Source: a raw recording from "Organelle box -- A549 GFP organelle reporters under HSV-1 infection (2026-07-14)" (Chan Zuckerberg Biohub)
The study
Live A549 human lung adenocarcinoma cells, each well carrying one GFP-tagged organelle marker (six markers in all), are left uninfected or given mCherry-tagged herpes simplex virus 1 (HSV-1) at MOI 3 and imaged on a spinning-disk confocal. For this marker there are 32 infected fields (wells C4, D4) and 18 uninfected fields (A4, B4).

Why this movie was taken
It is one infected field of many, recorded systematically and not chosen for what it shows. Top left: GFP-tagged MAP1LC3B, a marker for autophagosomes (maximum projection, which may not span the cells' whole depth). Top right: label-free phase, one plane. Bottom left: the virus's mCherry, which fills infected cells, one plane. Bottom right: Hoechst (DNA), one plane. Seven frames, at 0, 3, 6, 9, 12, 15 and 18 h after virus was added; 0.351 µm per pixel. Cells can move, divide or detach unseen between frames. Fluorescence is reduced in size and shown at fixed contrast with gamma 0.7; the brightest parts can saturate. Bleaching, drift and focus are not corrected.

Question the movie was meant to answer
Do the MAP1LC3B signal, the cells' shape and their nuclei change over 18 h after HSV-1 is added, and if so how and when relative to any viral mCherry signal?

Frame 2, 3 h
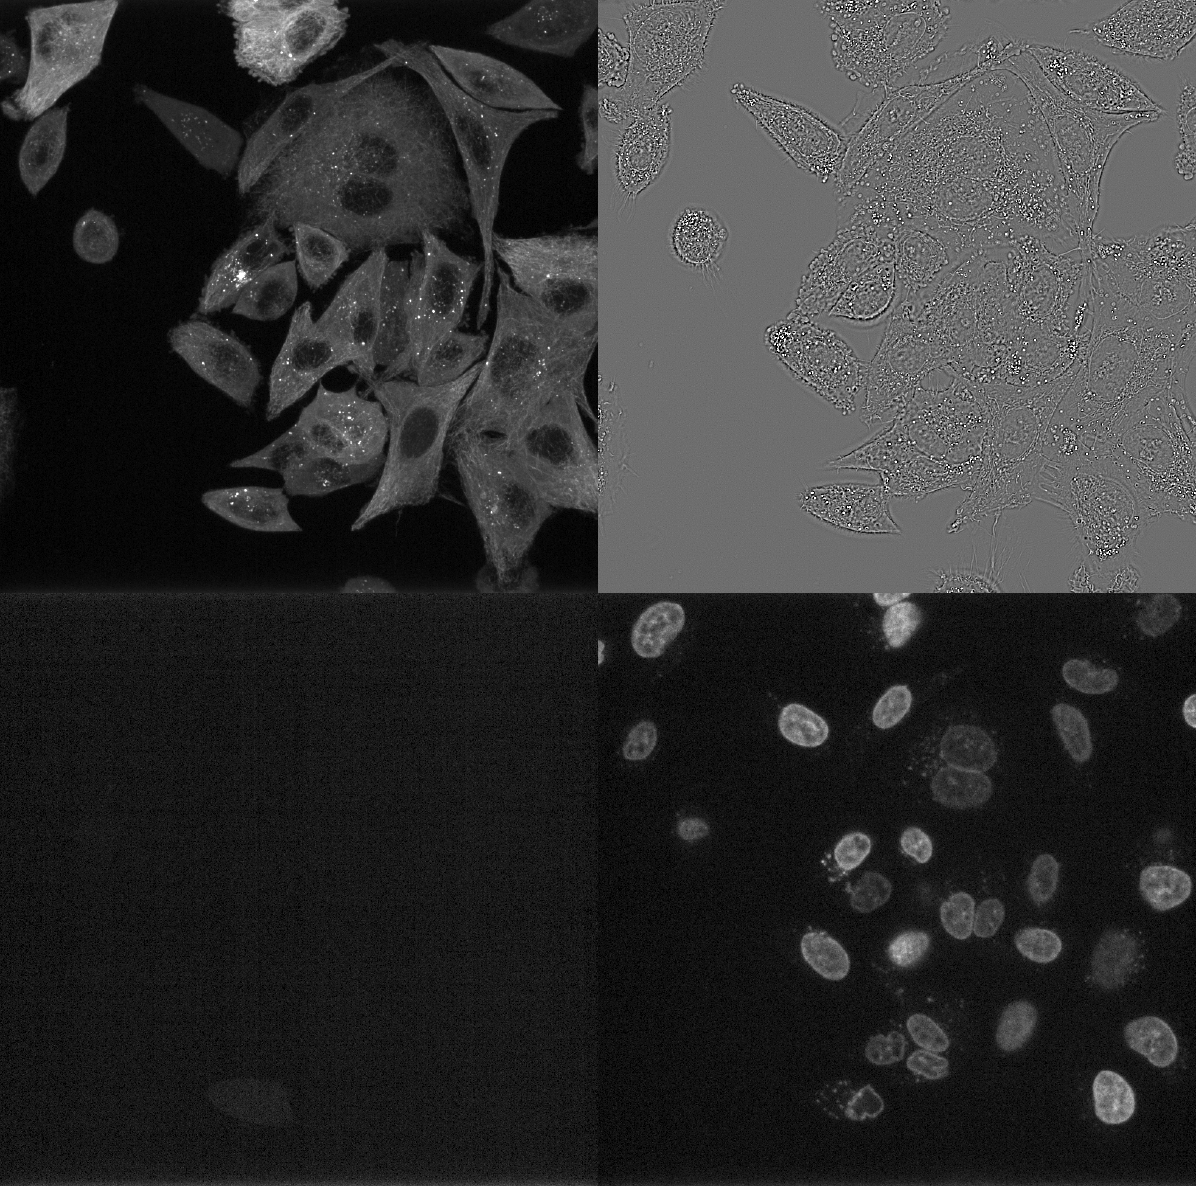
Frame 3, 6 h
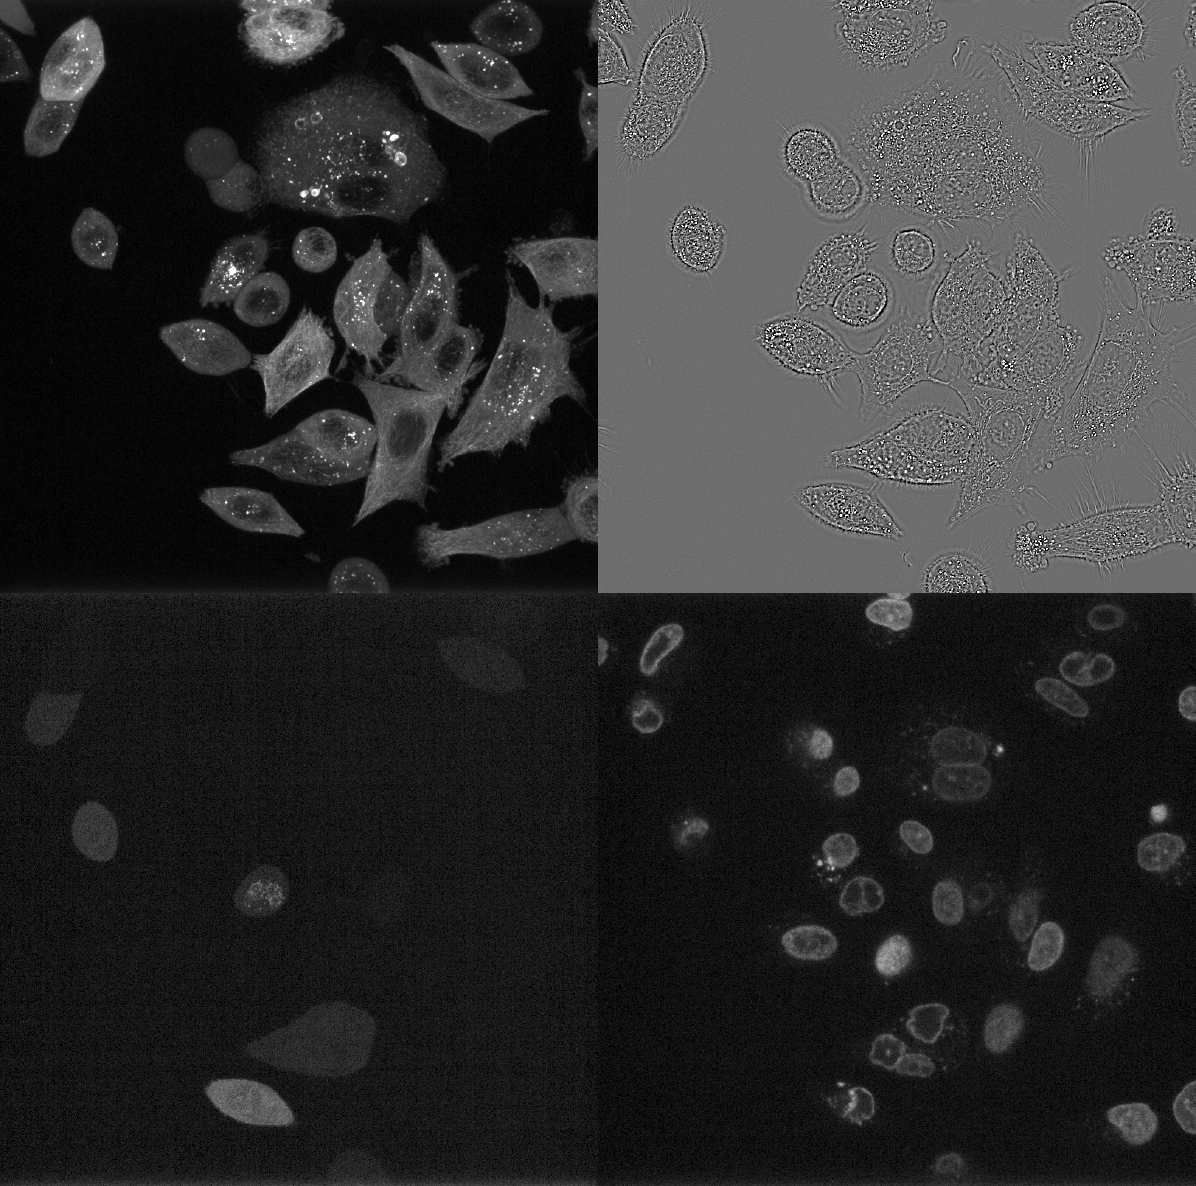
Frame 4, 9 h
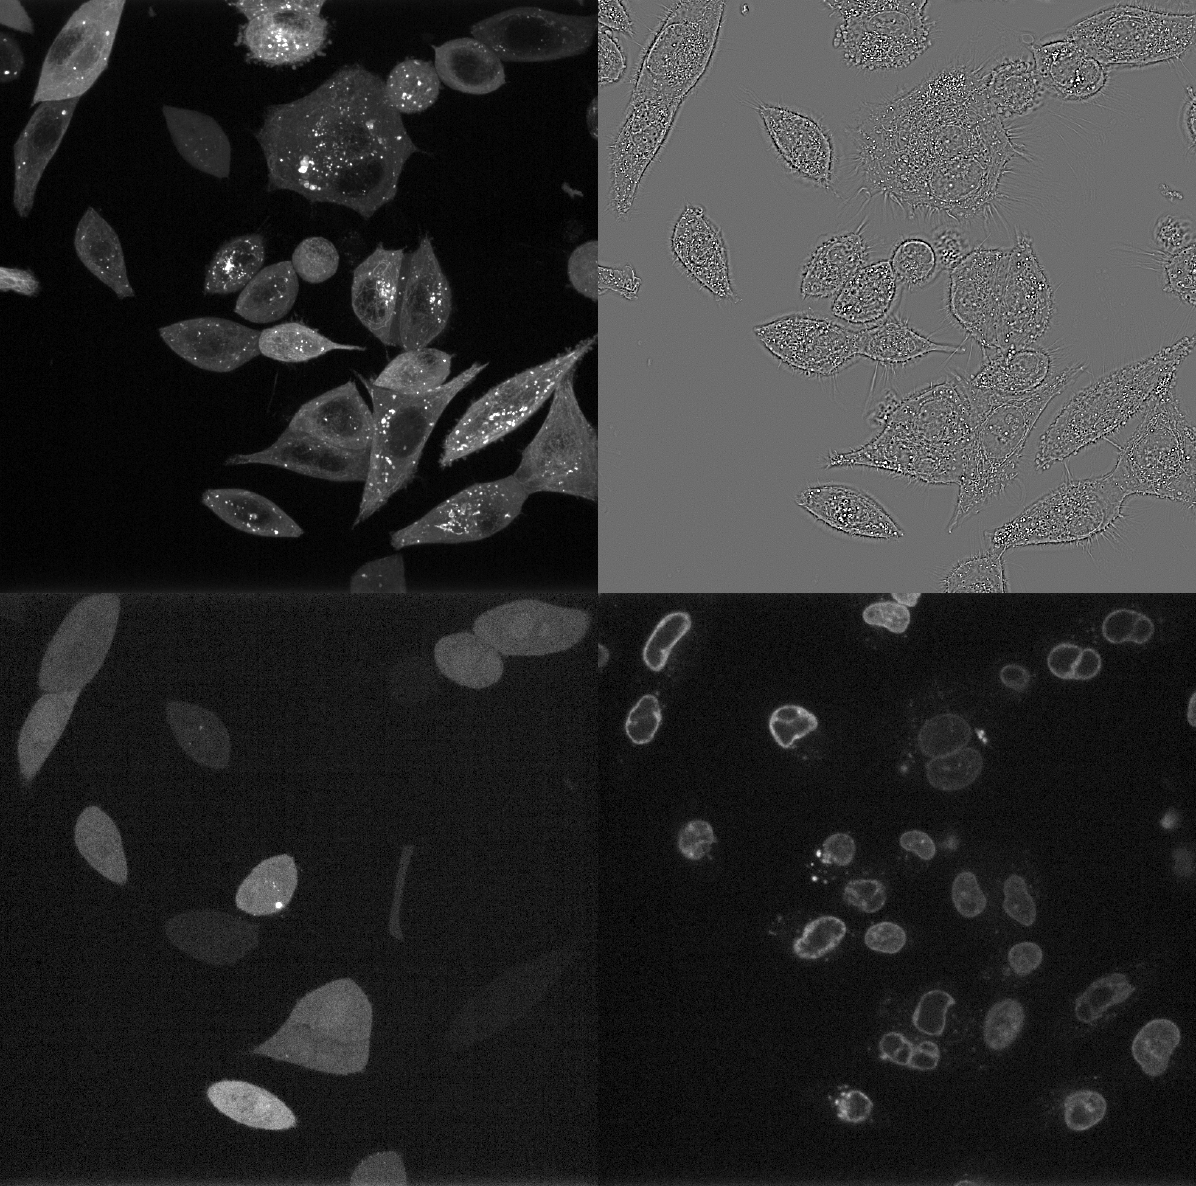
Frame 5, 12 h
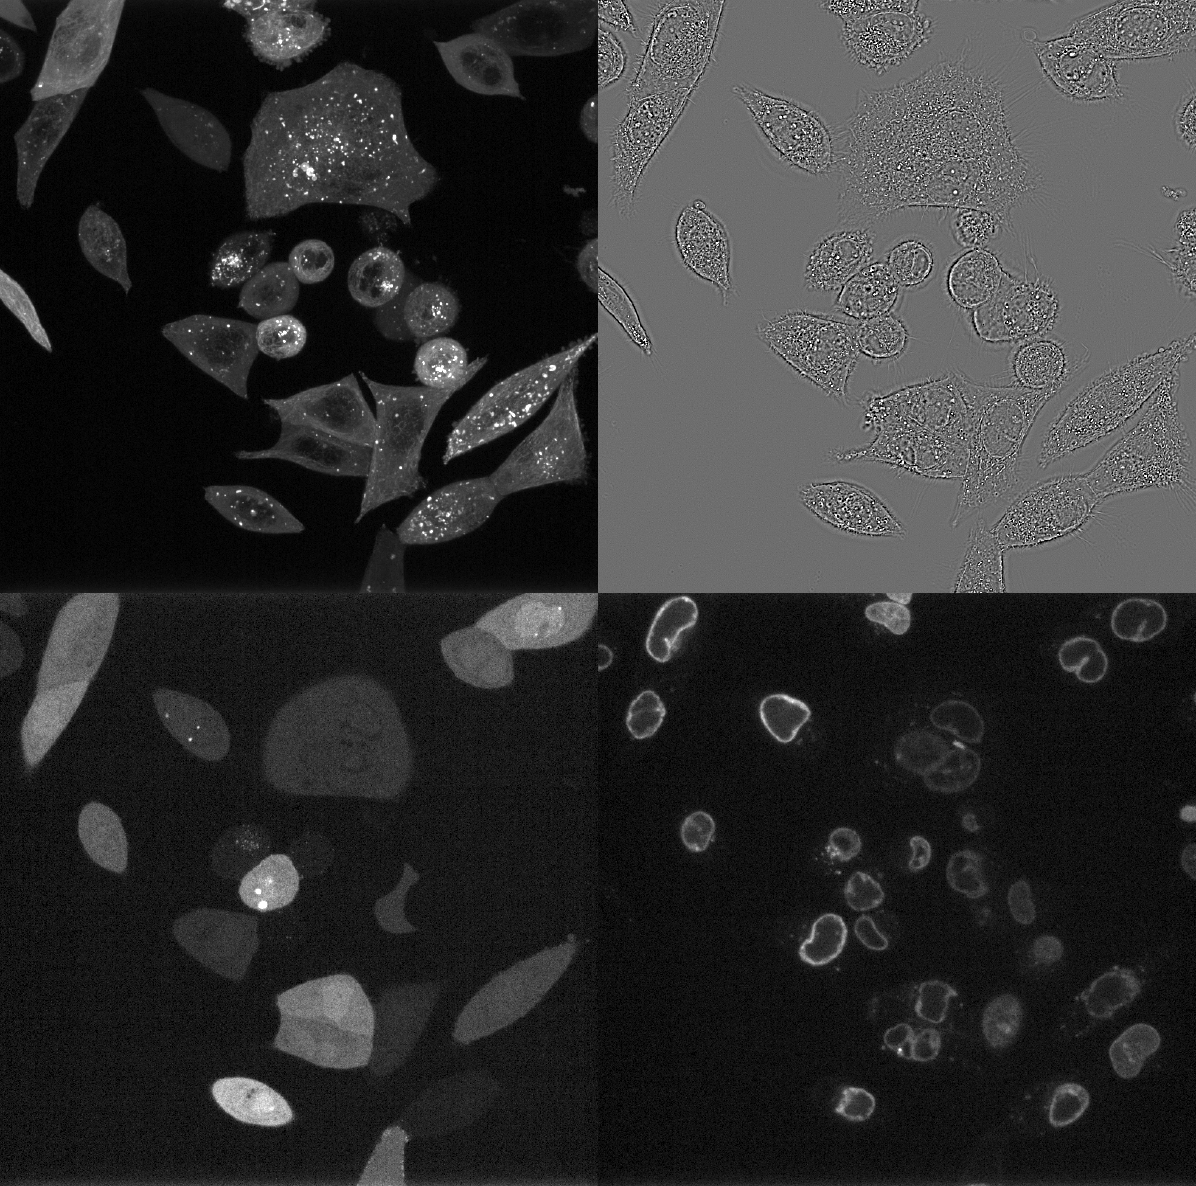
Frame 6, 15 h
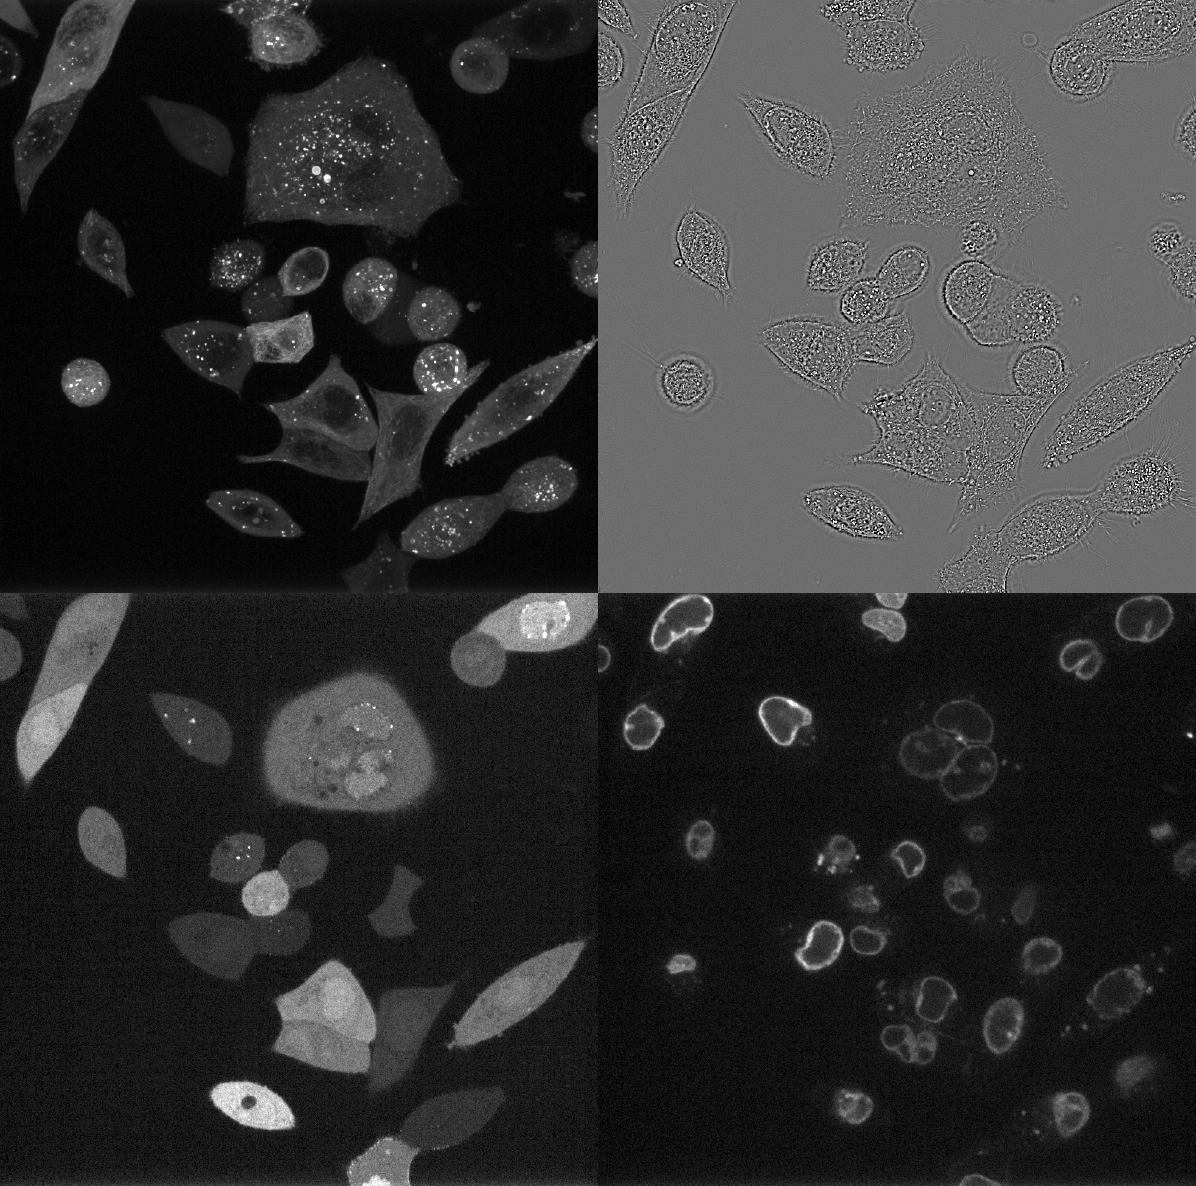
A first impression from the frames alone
Probable fusion of an infected rounded cell into the giant cell, adding an already hollow nucleus. Seen: a rounded neighbour with a small rimmed nucleus and a trace of mCherry touches the giant cell at 9 h. At 12 h the neighbour is gone, the giant cell has a third, hollow nucleus on that side, and faint mCherry fills its cytoplasm while its own two nuclei are still partly filled. All three nuclei stay together through 18 h. Inference: cell-cell fusion could have delivered viral products and replicating genomes into a cell that had stayed negative. Known: fusion is rare with wild-type HSV-1 (PMC5962101), so engulfment (entosis) or detachment with a previously hidden nucleus must also be considered.

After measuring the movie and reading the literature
HSV-1-infected cell fuses into a giant neighbour
Between 9 and 12 hours after herpes virus was added, a small rounded cell faintly showing virus vanished at the edge of a two-nucleus giant cell, which from then on had a third nucleus and one continuous virus-labelled cytoplasm, as expected if the two cells had fused.

Limits first. The tests that would settle this, a membrane marker, full stacks and minute-scale sampling, cannot be run on these movies. The claim that fusion delivered infection was tested indirectly and is not supported.

What is seen: a rounded A549 cell with faint viral mCherry touches a binucleate giant at 9 h. At 12 h it is gone and the giant has three nuclei, which stay together to 18 h.

Fusion explains this best. The resident nuclei keep their area (468, then about 482 um2) and a third of 223 um2 is added, with a Hoechst sum (95) like the partner's at 6 h (106). Giant GFP rises towards the partner's level (81 to 113; partner 169). Viral mCherry crosses from the third nucleus to the far cytoplasm with a largest step of 0.13-0.15, whereas touching or nested separate cells give 0.42-0.67. That speaks against overlap and engulfment.

Three candidates occurred in 4 infected fields opened: this one, D4_15 and D4_12. C4_4 had none, and 2 uninfected fields had none. Many touching infected cells did not merge. Fields were reviewed by eye, the two other candidates share a well, and denser controls hide mergers, so this is no rate and does not prove a viral cause.

Against the reading: the partner's nucleus measures 71 um2 at 9 h and the third nucleus 223 um2 at 12 h, which needs off-centre sectioning plus swelling. GFP sums rise instead of being conserved in all three candidates. The giant apparently takes up debris.

On delivery: the third nucleus is hollow first (core/rim 0.30 at 12 h) and the residents follow (0.34-0.35 at 18 h), as delivery predicts. But at most about 6% of the 12 h mCherry could have been carried over (66 of 1066), and an unfused binucleate cell in D4_15 went from 9 to 87 in one interval unaided.

Could the display have produced it? GFP is a maximum projection, which can hide a border or alter sums; mCherry, Hoechst and phase are single planes, which can miss a nucleus. A projection artefact would not affect single-plane mCherry, where the step test was made. Drift was about 5 px or less.

The record has no paper and is silent on fusion. The nearest opened paper, PMC5962101, calls cell fusion rare in HSV-1 infections and counts it in populations. New here are tracked individual events, with nuclei at different stages in one cytoplasm. The virus strain is unstated, so a partly syncytial stock remains possible. Counting nuclei over all 32 infected and 18 uninfected fields would test it.

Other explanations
1. Engulfment or entosis, about 4%. For: bright Hoechst clumps beside GFP rings at 6-9 h suggest the giant takes up debris. Against: no vacuole ring or local bright patch, no mCherry step around the third nucleus, and that nucleus stays large and intact to 18 h.
2. Partner detached and a hidden nucleus came into plane, about 5%. For: Hoechst is one plane, sampling is 3 h, and the area jump 71 to 223 um2 fits a different nucleus. Against: only two nuclei in Hoechst at 0, 3, 6 and 9 h and two shadows in the GFP projection; the third nucleus's Hoechst sum resembles the partner's at 6 h.
3. Partner lying over or under the giant, about 1%. Against: touching or nested cells keep a step of 0.42-0.67; none here.
4. Splitting or infolding of a resident nucleus, under 1%. For: infected nuclei do become bilobed. Against: resident areas are kept.
5. Cause of fusion: partly syncytial reporter virus, low-level wild-type fusion, or spontaneous A549 fusion. Strain not in the record; two control fields cannot exclude rare spontaneous fusion.
6. For the delivery claim: late independent infection by the inoculum, about 70%.

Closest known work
Nearest opened: PMC5962101 (keyword passages). Same: HSV-1, MOI 3, 12 h, syncytia scored (3 or more nuclei per cell). It says cell fusion rarely occurs in HSV-1 infections, that salubrinal or syncytial mutations raise it, and that a gB syncytial mutant prefers adjacent uninfected cells. Different: population counts, mostly Vero; no single tracked event or nuclear hollowing in the passages read. Left as new: tracked individual events in A549 with nuclei at different stages of hollowing in one cytoplasm.
PMC8472851 (opened at passages): review of gB/gK mutations that make multinucleated cells.
PMC13556964 (opened at passages): review of syncytium-forming HSV-1.
PMC8402672 (abstract opening only): multinucleated giant cells in HSV-1 skin lesions.
PMC4431828 (abstract only): varicella-zoster virus is fusogenic and transfers proteins from infected cells to axons.

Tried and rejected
- Automatic segmentations contaminated by touching cells (giant area 6350 um2 at 12 h; nuclei) were replaced by limited polygons and ray-traced outlines.
- GFP mass balance dropped as proof: sums rise in 3 of 3 candidates (2096 > 2944; D4_12 638 > 1107; D4_15 2941 > 3749), and maximum projection sums depend on shape.
- Rejected candidates: a C4_4 touching pair and a trinucleate C4_4 cell that stayed mCherry-negative beside a positive neighbour, a nested D4_12 pair, and a D4_15 touching pair that kept its border to the last frame.
- Idea that binucleate cells are favoured partners dropped: 3 of 3 candidates had one, but an unfused binucleate cell exists and binucleates are easier to notice.
- D4 frame times not assigned: one time point is missing.

